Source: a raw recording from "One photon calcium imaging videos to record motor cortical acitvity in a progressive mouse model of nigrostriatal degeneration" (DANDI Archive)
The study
MitoPark mice progressively lose nigrostriatal dopamine neurons. The authors imaged primary motor cortex (M1) repeatedly at several ages in MitoPark and control mice during a reach-to-grasp task.

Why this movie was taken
It is one of many recordings in that collection, not chosen for its content, and may be uneventful. It shows MitoPark mouse ncb2064 (sex not recorded) at the 20-week age point, freely moving; no reach times are given. Virally delivered CaMKII-GCaMP6f brightens as calcium rises when a neuron fires; cells are listed as layer 5 corticospinal. A head-mounted one-photon microscope views M1 from the side through a prism lens at 20 Hz. Left: fluorescence with out-of-focus glow; any vessels look dark. Right: same field, local dF/F minus its 25 px blur, zeroed at each pixel's 25th percentile, -0.2% (black) to +3.0% (white). Active neurons flash as bright spots; field-wide changes are removed, and vessel edges can show with motion or width changes. Clip 0 to 59.45 s, 171 frames, each averaging 7 raw frames (about 0.35 s), so faster events are blurred. It is an excerpt (raw frames 6426-7622 of 24950). No motion or bleaching correction; scale not recorded; orientation may be rotated or mirrored.

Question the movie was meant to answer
What does M1 neuronal activity look like at this age in this mouse, and which spots change, when and where?

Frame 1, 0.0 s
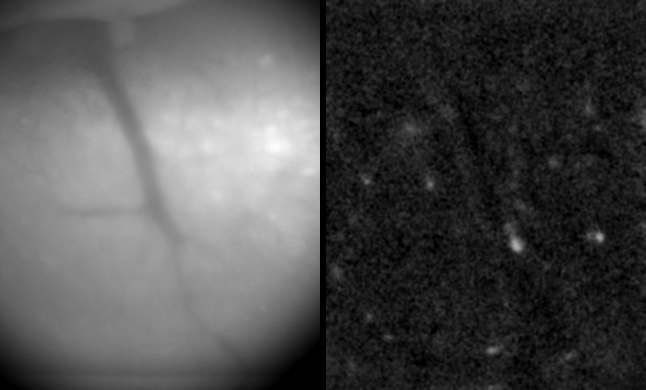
Corticospinal neurons in layer 5 of primary motor cortex send the cortex's output to the spinal cord, and their firing helps shape reaching and grasping. The cells here are listed as corticospinal; the CaMKII promoter marks excitatory neurons more broadly, so the movie itself does not prove that identity. Each spike opens voltage-gated calcium channels; GCaMP6f binds the incoming calcium and brightens, then dims over hundreds of milliseconds as pumps and buffers clear it, so a burst reads as a flash. In MitoPark mice, dopamine neurons lose mitochondrial function and gradually degenerate, which deprives the striatum of dopamine. In other work, dopamine loss alters motor cortical activity, probably through basal ganglia-thalamic loops, and toxin lesions of midbrain dopamine neurons also thin the dopamine fibres in M1 itself [PMC8525657]. This recording samples that cortex at 20 weeks, without known reach times.

At this moment only a small, scattered subset of neurons is active. The strongest calcium signal comes from a compact, probably somatic spot beside the main vessel, just beyond its side branch, with a dimmer neighbour touching it; another bright spot with a faint partner lies farther from the vessel, and several weaker ones are dispersed through the tissue. The branching vessel, probably a penetrating one, is dark because blood absorbs light and carries no indicator. The bright haze beside it reflects pooled indicator fluorescence from out-of-focus cells and neuropil, so it does not by itself mean stronger firing.

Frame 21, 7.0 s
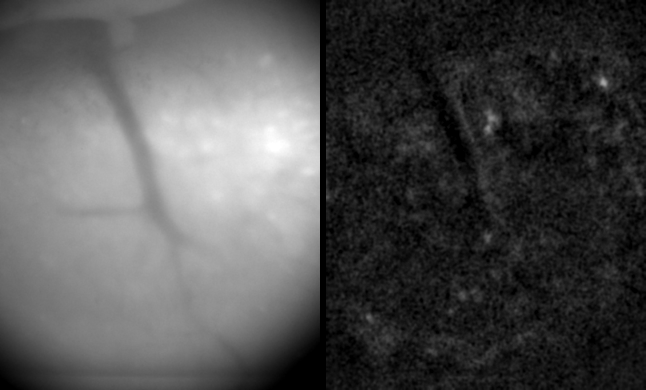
Corticospinal neurons go through a few seconds of staggered firing, then most fall quiet. By 1.0 s, the neuron far from the main vessel brightens strongly along with a nearby cell; both then fade over about 3 s. A tapered cell closer to the vessel's wide end signals first at 1.0 s, dips, then peaks harder around 2.8 s, its thin extension perhaps a proximal apical dendrite. Others are strongest at about 3.8-4.2 s, when the initial neuron beside the vessel, which had dimmed, brightens again. Several signals outlast a single GCaMP6f transient, so these cells probably fire repeated bursts. Their different timing suggests distinct inputs within a loosely shared active period, possibly movement-related, though no behaviour is given.

By 5.9 s most of these cells are near baseline, but the tissue as a whole is not silent: fluorescence across the whole field climbs by about 1.5% to a peak at 7.0 s while only a few spots stand out. It rises together on both sides of the vessel, so it probably reports calcium in neuropil and many out-of-focus cells, although blood or lamp changes are possible. The vessel's bright and dark edges swap sides over the same second, indicating slight tissue movement, so the newly bright patch beside it is a less certain sign of firing.

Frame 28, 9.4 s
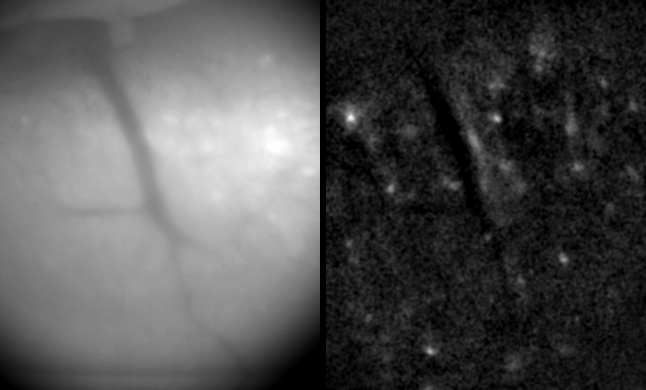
Corticospinal neurons enter a second period of staggered firing after a lull in which almost none stand out at 7.7 s and the field-wide glow of 7.0 s subsides. By 8.4 s a compact cell beside the main vessel has brightened sharply; it stays bright at 8.7 s, then dims through 9.4 s, as expected when firing stops or slows and calcium is cleared. It lies almost where the uncertain patch was at 7.0 s, so that patch may have included real activity. A second cell farther from the vessel peaks near 8.7 s, while one across the vessel rises from 8.7 s and is strongest at 9.4 s, as weaker cells appear on both sides. Another cell, near the deep edge of the tissue, is active from 8.4 s onward.

Neighbours thus fire at different times, yet fluorescence of the whole field climbs again by about 1.5% from 8.4 to 9.4 s. That combination suggests a shared drive, seen as pooled neuropil and out-of-focus calcium, reaching cells with distinct inputs or excitability. The paired vessel edges at 7.3 s and again from 9.1 s indicate tissue displacement, perhaps from the mouse moving, so the streak along the vessel is not reliable firing.

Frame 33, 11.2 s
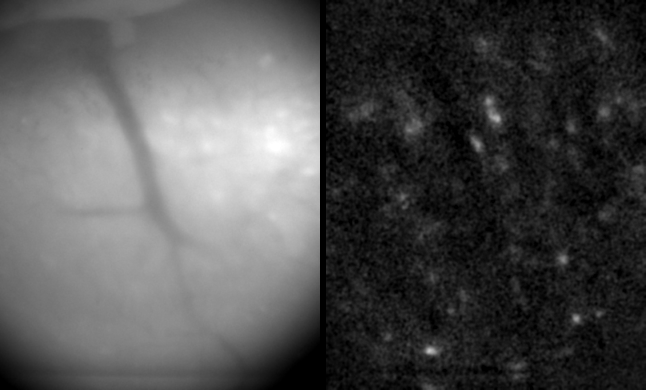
Corticospinal neurons keep passing activity from one small subset to another, so this second active period is a changing sequence of cells rather than one shared burst. The cell across the vessel that was strongest at 9.4 s fades within about 0.7 s, while one far from the vessel, toward its wide end, rises and stays bright at 10.1-10.5 s before dimming. Beside the vessel, one cell dims and then brightens again at 10.5 s; by 10.8 s an adjoining spot joins it, either a close neighbour or part of the same cell, and both persist.

Toward the vessel's tapered end, two neurons lose their signal by 10.5 s and are bright again at 11.2 s, probably from renewed firing, although a focus shift could contribute. The paired vessel edges have largely gone by 11.2 s as the tissue settles, so the compact spot now beside the vessel is more likely a firing cell than the earlier streak was.

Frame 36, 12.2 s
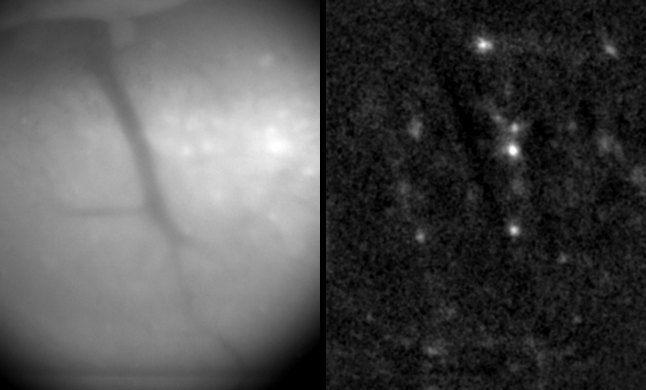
The second active period continues, but firing moves to a different subset of corticospinal neurons. A cell beside the vessel, just past the side branch, appears at 11.5 s, peaks at 11.9 s and is slightly dimmer by 12.2 s; the neuron that was brightest at 0 s lies about two spot widths deeper and stays quiet, so this is a different cell. A cell farther up, a short distance from the vessel, emerges at 11.9 s and becomes the brightest by 12.2 s, with a smaller neighbour lighting up beside it. Its compact shape, and the matching spot in the raw fluorescence, favour a real calcium rise over displaced tissue. A neuron near the vessel's wide end climbs steadily throughout, probably as repeated spikes add calcium faster than it is cleared.

Meanwhile, the adjoining spots beside the vessel and the cells toward its tapered end fade over about 1 s, consistent with calcium clearance after firing slows. Across the vessel, one cell is strongest at 11.5-11.9 s and then dims, so the handover is staggered rather than a single switch.

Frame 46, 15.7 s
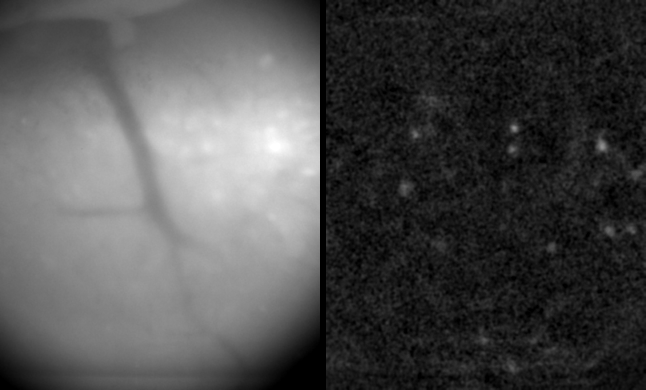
The second active period peaks again in a few corticospinal neurons, then winds down. The small neighbour noted at 12.2 s outshines its partner by 12.9 s, and the partner dips at 13.3 s before recovering; these separate time courses favour two cells over one. A neuron farther from the vessel lights up by 12.9 s, with a faint process toward the vessel's wide end, possibly an apical dendrite.

At 14.0 s these three and a cell across the vessel are bright together, suggesting a brief shared input. A focus shift could add to this, but the cell near the wide end and those toward the taper fade meanwhile, arguing against focus alone.

All four then dim over about 1.7 s without fully vanishing, slower than one GCaMP6f transient, so firing probably tapers off. Another cell across the vessel is strongest around 14.7-15.0 s, and only weak signals remain at 15.7 s, including a faint new pair far from the vessel.

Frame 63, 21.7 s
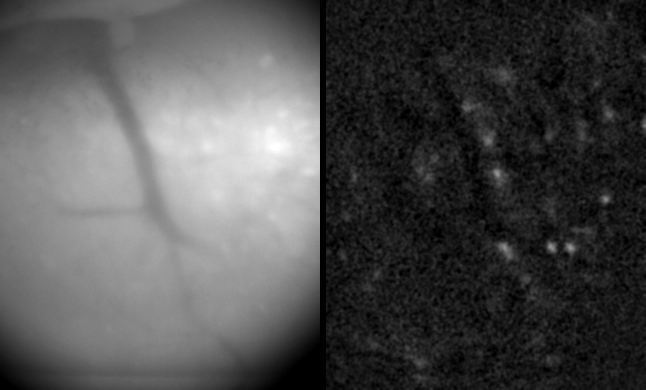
Corticospinal neurons enter a third, more local active period, led by three cells around and beyond the side-branch level, on the brighter-haze side of the vessel. The one nearest the vessel jumps from faint at 15.7 s to the brightest in the field by 16.4 s, when a thin process briefly shows running from it away from the vessel's wide end, perhaps a basal dendrite or axon. As it dims, a second and a third farther out rise by 17.8 s; the second is strongest at 18.5 s and the third stays bright to 19.6 s. Matching spots in raw fluorescence support real calcium rises. Steps of about a second are far too slow for axonal or synaptic delay, so the outward order probably reflects staggered input or burst length rather than a travelling signal. All three are still above baseline at 20.6 s, and the first brightens again at 21.0-21.3 s, which indicates a separate burst and argues further against a one-way wave.

Elsewhere, firing is briefer: one cell across the vessel at 16.8 s, another far toward the wide end around 19.2 s. At 21.7 s a new neighbour joins the first cell. The spots lining the vessel then are less certain, since tissue displacement or a vessel-width change could produce them.

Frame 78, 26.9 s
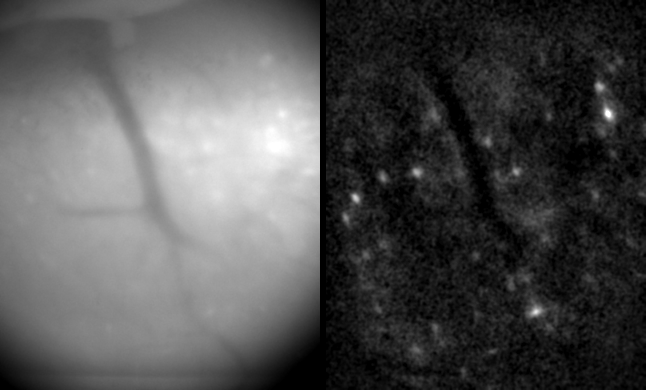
Corticospinal neurons pass firing between small subsets, then enter a broader active period by 26.9 s. The pair beyond the side branch fades by 22.4 s as two cells nearer the vessel's wide end brighten in turn. A vessel-side spot is strong at 23.4 s, dim at 25.2 s and sharply bright at 25.9 s; its compact, recurring signal suggests that one of the doubtful spots at 21.7 s was a real cell firing in separate bursts. Across the vessel, another cell is active from about 23 to 26 s.

Far from the vessel, one neuron strengthens from 24.5 s, probably as sustained firing accumulates calcium. At 25.9 s a thin process extends from it toward the wide end, perhaps its apical dendrite; the spot beyond it at 26.9 s could be a neighbour or part of that dendrite.

At 26.9 s several cells across the vessel and one toward the taper are also bright, suggesting shared drive. Fluorescence of the whole field rises with them, from about 0.7% above baseline at 26.2 s to about 2.2% at 26.9 s, its highest so far. The vessel brightens slightly less than the tissue and so looks darker by contrast, consistent with calcium rising in neuropil and out-of-focus cells, though a small displacement adds to its dark edge and dilation could contribute.

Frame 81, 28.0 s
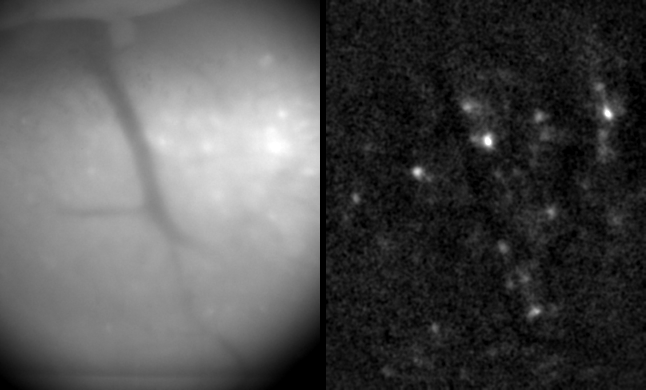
The active period continues with about as many strongly firing corticospinal neurons, while some of the weaker signals drop out. On the brighter-haze side, a cell beside the vessel is faint at 26.9 s, climbs through 27.6 s and is among the brightest at 28.0 s, with a matching spot in raw fluorescence. That steady rise over about 1 s suggests repeated spikes adding calcium. A dimmer spot on its vessel side is nearly as bright at 27.6 s but does not follow the jump, so it is probably a separate cell or process. Another spot toward the wide end emerges at 28.0 s.

Across the vessel, one neuron stays active and peaks near 27.6 s while its outer neighbours fade, so their shared drive was brief. The far neuron also stays bright as the spot beyond it dims, slightly favouring a separate neighbour over its dendrite.

The field-wide glow falls by about half by 28.0 s and the vessel's dark contrast weakens with it, compatible with neuropil calcium clearing, though tissue or vessel movement remains possible.

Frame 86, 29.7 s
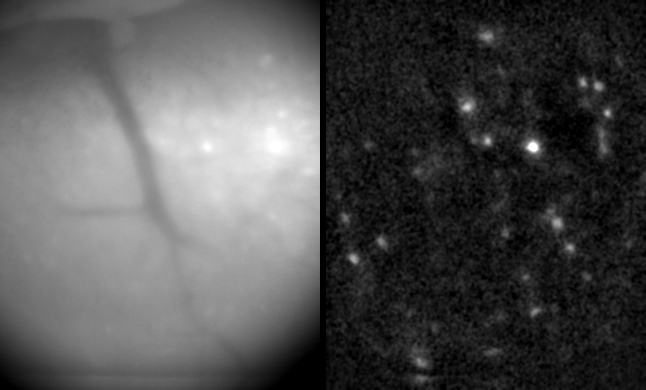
Firing passes to another corticospinal neuron. Farther from the vessel on the brighter-haze side, a cell emerges at 28.3 s, climbs for about a second and is the brightest in the field by 29.4-29.7 s, with a clear raw-fluorescence match. That slow climb probably reflects sustained spiking that adds calcium faster than it is cleared. The vessel-side neuron stays strong until 29.0 s, then dims, while its neighbour toward the wide end brightens. These opposite changes, with the vessel steady, argue against a focus shift.

The far neuron gradually fades. The spot beyond it brightens at 28.7 s and a third beside that peaks at 29.4 s; their separate timing strengthens the case for neighbouring cells rather than one dendrite. The elongated signal on the far neuron's other side may still be a process.

Across the vessel, the previously active neuron fades by 29.4 s as two others strengthen, and two cells on the haze side toward the taper brighten in sequence. Recruitment thus widens again, but staggered, suggesting varied inputs rather than one synchronous drive.

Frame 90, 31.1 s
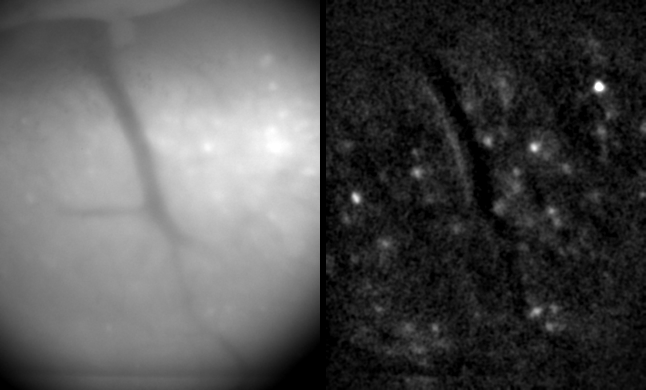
Firing is handed to new corticospinal neurons while the previous leaders wind down. The cell that dominated at 29.7 s dims steadily but remains active at 31.1 s, consistent with slowing spiking plus calcium clearance. On the haze side just past side-branch level, another neuron flares to near the top of the range at 30.1 s and fades by 31.1 s, a burst of about a second. The spot beyond the far neuron first weakens, then jumps by 30.8 s and is the brightest in the field at 31.1 s. The far neuron keeps fading meanwhile, so these are almost certainly separate cells. The elongated signal on the far neuron's other side fades alongside it, compatible with a process of that cell.

A vessel-side neuron peaks briefly at 30.4 s. Across the vessel, one cell peaks at 30.8 s and another, farther out, is strong by 31.1 s as the two active there earlier fade. Toward the taper, a cell brightens by 30.4 s and neighbours join at 31.1 s. The whole field brightens again with them, to about 1.9% above baseline at 31.1 s, suggesting renewed shared drive.

Paired vessel edges from 30.1 s suggest tissue displacement, possibly from movement. The broad, soft patch beside the vessel near the side branch appears with them, so it is weaker evidence of firing than the compact cells.

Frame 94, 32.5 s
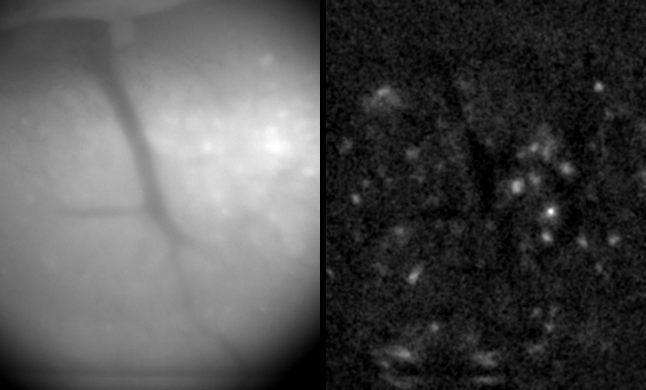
Firing shifts to a cluster of corticospinal neurons on the brighter-haze side, around the side-branch level, as the earlier leaders wind down. Part of the soft patch I doubted at 31.1 s sharpens into a compact cell by 31.8 s and stays bright at 32.5 s after the paired vessel edges fade, so that part was probably real firing. A cell farther out climbs to become the brightest in the field by 31.8 s and holds there, consistent with sustained spiking. Its neighbour toward the taper jumps at 32.2 s, and others light up farther from the vessel by 32.5 s.

Two spots flanking an already active cell toward the wide end are clearest at 31.8 s, then dim, suggesting briefer bursts. The spot beyond the far neuron fades over about 1.4 s. The outer cell across the vessel is still climbing at first, peaks at 31.5 s and halves by 32.5 s, while another there appears at 32.2 s. The elongated streaks near the tissue edge and the diffuse new patch across the vessel could reflect displacement, which is largest at 32.2 s, or out-of-focus signal.

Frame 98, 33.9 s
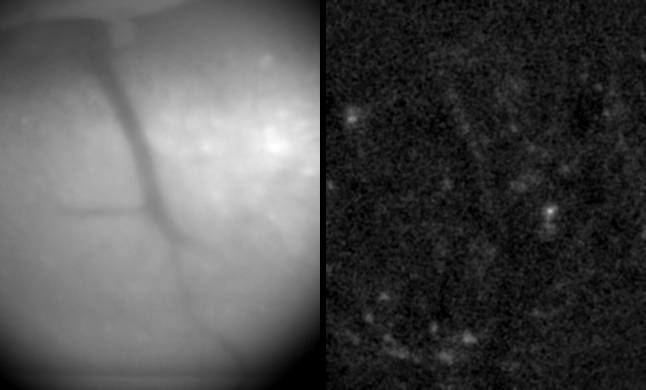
Most of the corticospinal population winds down, leaving one prominent neuron as the broad active period ends. The brightest cell at side-branch level loses about a third of its signal by 33.2 s and then holds steady to 33.9 s, so it probably keeps spiking at a lower rate. The cells between it and the vessel fade over about 1 s, consistent with calcium clearance once firing stops. Its taper-side neighbour is already dim by 32.9 s; the softer signal that then appears between the two lies closer to the bright cell, so it may be a process of that cell or another neuron rather than the neighbour firing again. The field-wide glow outlasts the single cells: it is still about 1.4% above baseline at 33.2 s and falls to about 0.5% by 33.9 s, so pooled activity out of focus probably ends slightly later.

A vessel-side cell flashes at 32.9 s and is nearly gone by 33.6 s, suggesting a single short burst. Across the vessel, the diffuse patch disappears by 33.2 s, and a different, far-out cell emerges by 33.6-33.9 s. New spots near the tapered end at 33.9 s could be renewed firing, but the thin vessel-edge line at 33.6 s suggests slight displacement, so those beside the tissue edge remain uncertain.

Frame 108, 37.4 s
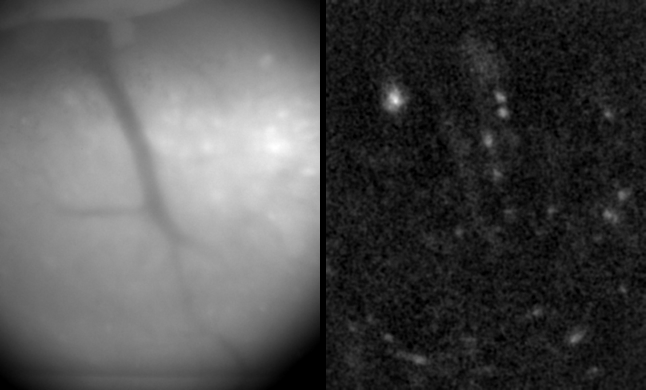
After a short lull, firing resumes in corticospinal neurons nearer the vessel's wide end. On the brighter-haze side, one cell is bright by 35.7 s, peaks at 36.0 s and then declines steadily, while a touching partner fires at 36.4 s, dims, and fires again at 37.1 s, when it outshines the first. Both have dimmed to a similar level by 37.4 s. The partner's two peaks against the first cell's single decline make these almost certainly two neighbours with overlapping bursts. Two spots closer to the side branch are clear at 37.4 s. One lies near a spot seen on the vessel streak at 36.7 s, but both remain compact after the streak, probably displacement or a vessel-width change, has faded, which favours real firing.

Across the vessel, the far-out cell falls quiet by 35.0 s. A different neuron appears by 35.7 s, stays modest for about a second, then jumps to the brightest in the field at 37.4 s, suggesting low-rate spiking followed by a stronger burst. Its soft halo may be neuropil or defocus. A cell near the side branch is active at 35.0-35.7 s and again at 36.7 s, consistent with separate bursts.

The neuron that outlasted the previous period declines over about 3 s, probably through slowing spiking. The streaks near the tissue edge remain uncertain.

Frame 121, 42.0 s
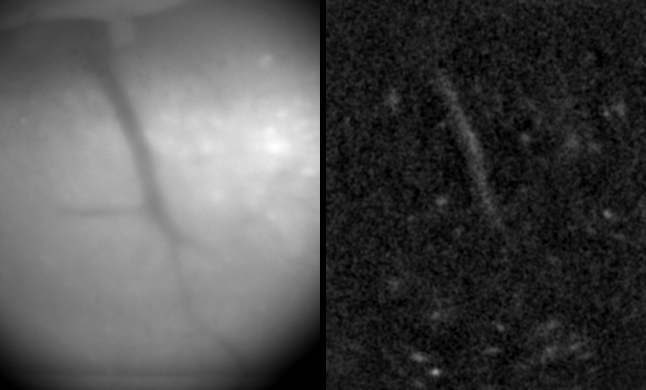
Corticospinal firing falls back toward a lull, carried by a few neurons at a time. The cell across the vessel that led at 37.4 s stays bright at 38.1 s, then declines to a faint signal by about 40.6 s, slower than one GCaMP6f transient and consistent with tapering spiking. Between it and the vessel, a neuron appears by 38.1 s, weakens by 39.9 s, brightens again at 40.6 s and has faded by 42.0 s. This second rise while its neighbour dims favours a separate burst over a focus shift.

On the brighter-haze side, the two spots nearer the side branch are largely gone by 38.1 s, and the pair fades soon after. Two neurons then signal briefly: one near the side branch at 40.6 s and one on the haze side at 41.3 s, suggesting short bursts.

The field-wide glow also sinks to its lowest level of the recording so far, between 39.5 and 42 s, so single cells and pooled activity are quiet together. The bright streak along the vessel trunk at 42.0 s coincides with a small sideways tissue displacement and no fall in the surrounding glow, so it is best read as a displaced vessel edge rather than a neuropil or vascular response. The flickering signals near the tapered end remain uncertain.

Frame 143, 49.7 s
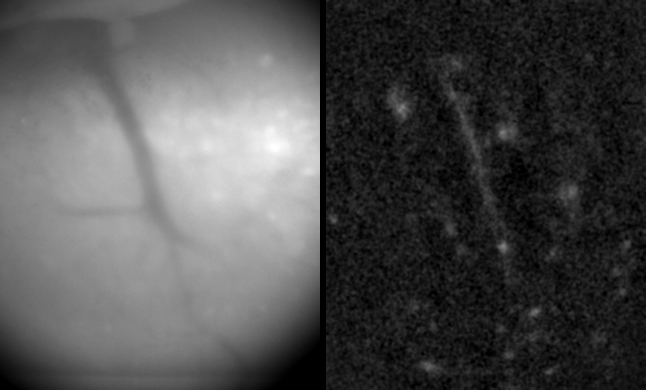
Corticospinal firing stays sparse and comes out of the lull one neuron at a time, then spreads to a small group. Across the vessel, the same neuron that fired at 38.5 and 40.6 s is bright again at 43.4 s, dim at 44.1-44.4 s, bright at 45.8 s and gone by 48.3 s. Its compact signal returns at the same spot each time, so it is a single cell that bursts repeatedly, every 2-3 s. The vessel's paired edges at 45.8 s indicate displacement, and a field-wide glow of nearly 1% accompanies it, but this cell was already bright before either appeared.

By 47.2 s, two pairs of spots appear beside the vessel on the brighter-haze side. The pair nearer the side branch soon fades. In the other, the vessel-side member is the neuron that burst repeatedly at 23-31 s; it peaks at 48.3 s and is nearly gone at 49.7 s while its outer partner strengthens, which favours two neighbouring cells.

A spot over the vessel just past the side branch persists from 47.2 s, probably reflecting repeated spiking. Across the vessel, a broad signal from 48.3 s that gains a sharper core sits exactly where the leader of 37.4 s was, so that cell is probably becoming active again, blurred by defocus or neuropil. Another neuron farther out on the haze side is active at 49.7 s.

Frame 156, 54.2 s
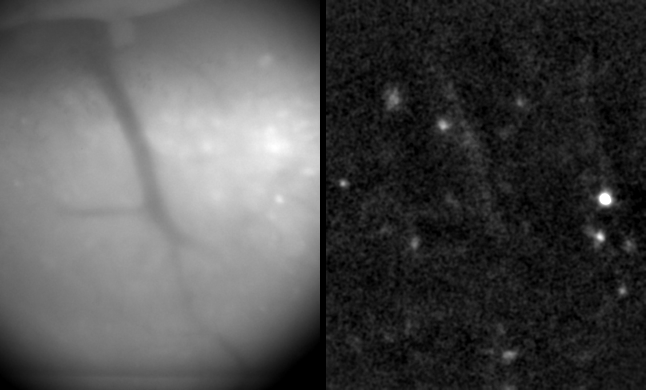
Firing concentrates in a compact group of corticospinal neurons far out on the brighter-haze side, after the group active at 49.7 s drops out within about 0.7 s. One of these neurons, the same cell that stayed bright around 19 s, appears by 51.1 s and keeps climbing for more than 3 s, reaching about 7.6% above its baseline in the raw fluorescence at 54.2 s. So long a climb means that spikes keep adding calcium faster than it is cleared. A faint line runs from it toward the vessel's wide end at 52.8-54.2 s, spreading at its far end at 53.5 s. It could be calcium in its apical dendrite, though out-of-focus signal or displacement is possible.

Two touching spots toward the taper swap dominance between 51.8 and 52.8 s, also in the raw fluorescence, favouring two cells over one; the later of them is the far neuron that fired at 1.0 and 23 s. A third neuron beyond them is bright at 52.8 s and much dimmer by 54.2 s, suggesting a shorter burst.

Across the vessel, the leader of 37.4 s weakens, then fires again and peaks around 52.8 s with a tighter core. Its neighbour nearer the vessel, the repeatedly bursting cell, is active at 51.1 s and again at 54.2 s, and a far-out cell there begins to rise by 53.9 s.

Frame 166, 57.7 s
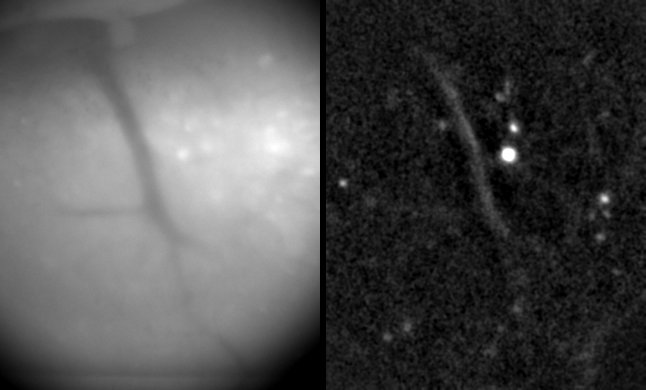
Corticospinal firing passes from the far-out group to neurons nearer the vessel on the brighter-haze side. The far-out leader begins to fall by 54.6 s and loses about two thirds of its calcium signal by 57.7 s, halving in roughly 2 s, much slower than GCaMP6f clearance alone, so its spiking probably slows rather than stops. Its touching partner fades sooner, and two cells toward the taper signal around 54.9-55.3 s, one of them a cell that also fired at 1.4 s.

Closer to the vessel's wide end, the partner cell of the 37.1 s pair is bright by 56.0 s and nearly gone by 57.7 s. Meanwhile another, toward the side branch, emerges at 56.7 s and climbs within about a second to become the brightest in the field, with a clear raw-fluorescence match; a smaller neighbour, which last fired at 12-16 s, joins at 57.7 s. The steep climb suggests a high-rate burst.

Across the vessel, a far-out cell peaks at 54.9-55.3 s, then fades unevenly. The repeatedly bursting vessel-side cell dips, is bright again at 56.0-57.0 s, then fades, while the broad signal dies away. The recurring vessel streak comes and goes with small sideways displacements, but the neurons' opposing time courses show that displacement does not drive their changes.

